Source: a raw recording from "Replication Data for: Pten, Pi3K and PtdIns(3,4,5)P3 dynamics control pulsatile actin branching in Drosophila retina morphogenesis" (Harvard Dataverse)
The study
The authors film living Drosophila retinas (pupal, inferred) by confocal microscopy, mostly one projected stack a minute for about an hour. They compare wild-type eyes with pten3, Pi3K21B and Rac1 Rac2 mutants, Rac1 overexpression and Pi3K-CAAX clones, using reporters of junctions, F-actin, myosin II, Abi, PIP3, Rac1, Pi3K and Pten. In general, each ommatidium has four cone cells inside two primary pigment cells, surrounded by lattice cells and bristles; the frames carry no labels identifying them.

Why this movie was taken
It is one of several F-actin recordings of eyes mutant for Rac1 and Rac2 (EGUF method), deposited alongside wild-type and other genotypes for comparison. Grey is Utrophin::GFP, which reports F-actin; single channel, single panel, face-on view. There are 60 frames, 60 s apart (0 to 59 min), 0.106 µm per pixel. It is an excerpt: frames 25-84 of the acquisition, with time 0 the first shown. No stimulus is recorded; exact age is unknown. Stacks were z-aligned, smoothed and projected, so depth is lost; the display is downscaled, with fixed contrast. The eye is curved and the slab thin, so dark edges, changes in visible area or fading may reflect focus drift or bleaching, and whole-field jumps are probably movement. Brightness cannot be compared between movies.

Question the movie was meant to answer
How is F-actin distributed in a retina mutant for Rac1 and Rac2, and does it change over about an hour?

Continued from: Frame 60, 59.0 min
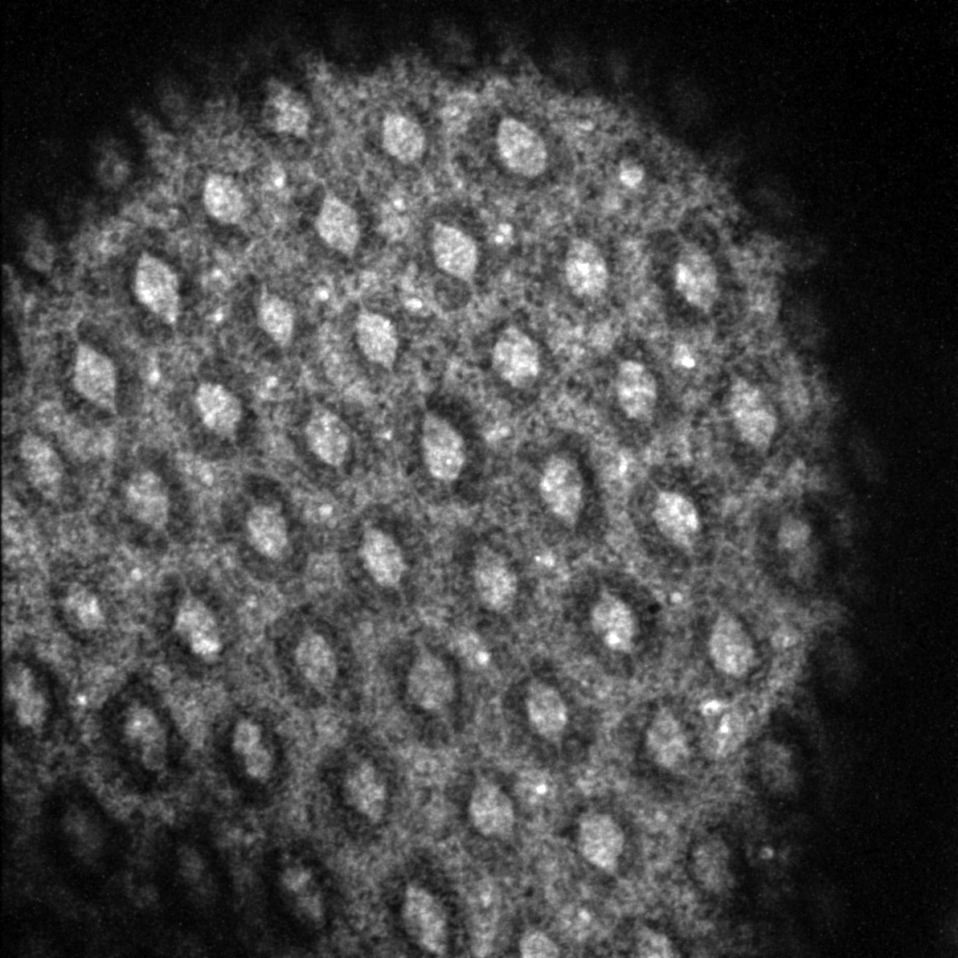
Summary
The fly retina is an epithelium of repeating ommatidia whose cell contacts depend on a balance between myosin II shortening and actin-driven expansion, the latter partly through Rac and WAVE. In this Rac1 Rac2 mutant eye, the ommatidia that stay in view keep their neighbours from 0 to 59 minutes, about 11.6 µm apart. Each has an F-actin-rich, usually spindle-shaped core, probably including cone-cell surfaces, inside an actin-poor collar about 2.3 µm wide. Averaged over minutes, a thin actin line crosses the collar from each tip of the core, where two primary pigment cells probably meet. Compact foci recur at alternate corners of the ommatidia throughout the hour and are probably bristle-group actin. Thin rims outline rounded profiles between ommatidia; in one patch they are clearest up to about 18 minutes and then lose some contrast, but averaged outlines remain. Strands, such as an arc at 43 minutes, are brief. One small core dims from 44 to 52 minutes and largely recovers by 54. Cores fade along the upper and right margins, mostly between 26 and 48 minutes, so moving optical depth probably explains much of this variation.

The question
The movie answers this partly. F-actin is concentrated in the ommatidial cores and in foci between them, with a grainy mesh elsewhere; single frames, such as 0, 30 and 59 minutes, show no crisp lattice of contacts, although averaging reveals faint cell outlines. Over the hour, neither the distribution, core shape, collar width nor spacing changes in a sustained direction. Most frame-to-frame flicker of the mesh is noise, with slower change beneath it that drift or real turnover could cause. In two wild-type recordings of the dataset, thin actin lines form a clear, narrow lattice between broader collars, with a bright focus at alternate corners; in the one measured, nearest ommatidia are about 15 µm apart, against about 12 µm here. Two other mutant eyes resemble this one, with wide grainy regions between ommatidia. This supports a weaker, wider lattice region in the mutants, but age and depth are unmatched. Wild-type lattice cells are known to pulse their medial and junctional actomyosin (PMC12848579); without junction labels, this movie cannot tell whether such pulses are lost.

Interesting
1. Two ommatidia, one central and one near the upper-right margin, have smaller cores than their neighbours all hour, about 8–11 and 7 µm² against a median of 13. They could contain fewer or smaller cone cells, or sit tilted. I am confident of the size, not the cause. Full-depth stacks with junction and cone-cell markers, compared with wild type, would tell.

2. Foci recur at alternate corners of the ommatidia, sometimes as pairs or rods, matching the places of the bright foci in wild type. They may be bristle-group bundles that persist without Rac1 and Rac2, perhaps built by formins or with help from the related GTPase Mtl. Formins do build other actin bundles in this eye, in the primary pigment cells (PMC12848579). Bristle identity is likely; the assembly route is a guess. A bristle marker, photobleaching, and formin or Mtl knockdown would test both.

3. Most cores taper to two points all hour, each continued by an actin line across the collar. Tension from contacts between primary pigment cells could pull on the cone cells into this shape, whereas wild-type cores look rounder; a younger stage or a different depth could also do it. Confidence in the shape is high, in the cause low; depth-resolved imaging of staged eyes with myosin II and laser cuts of those contacts would test it.

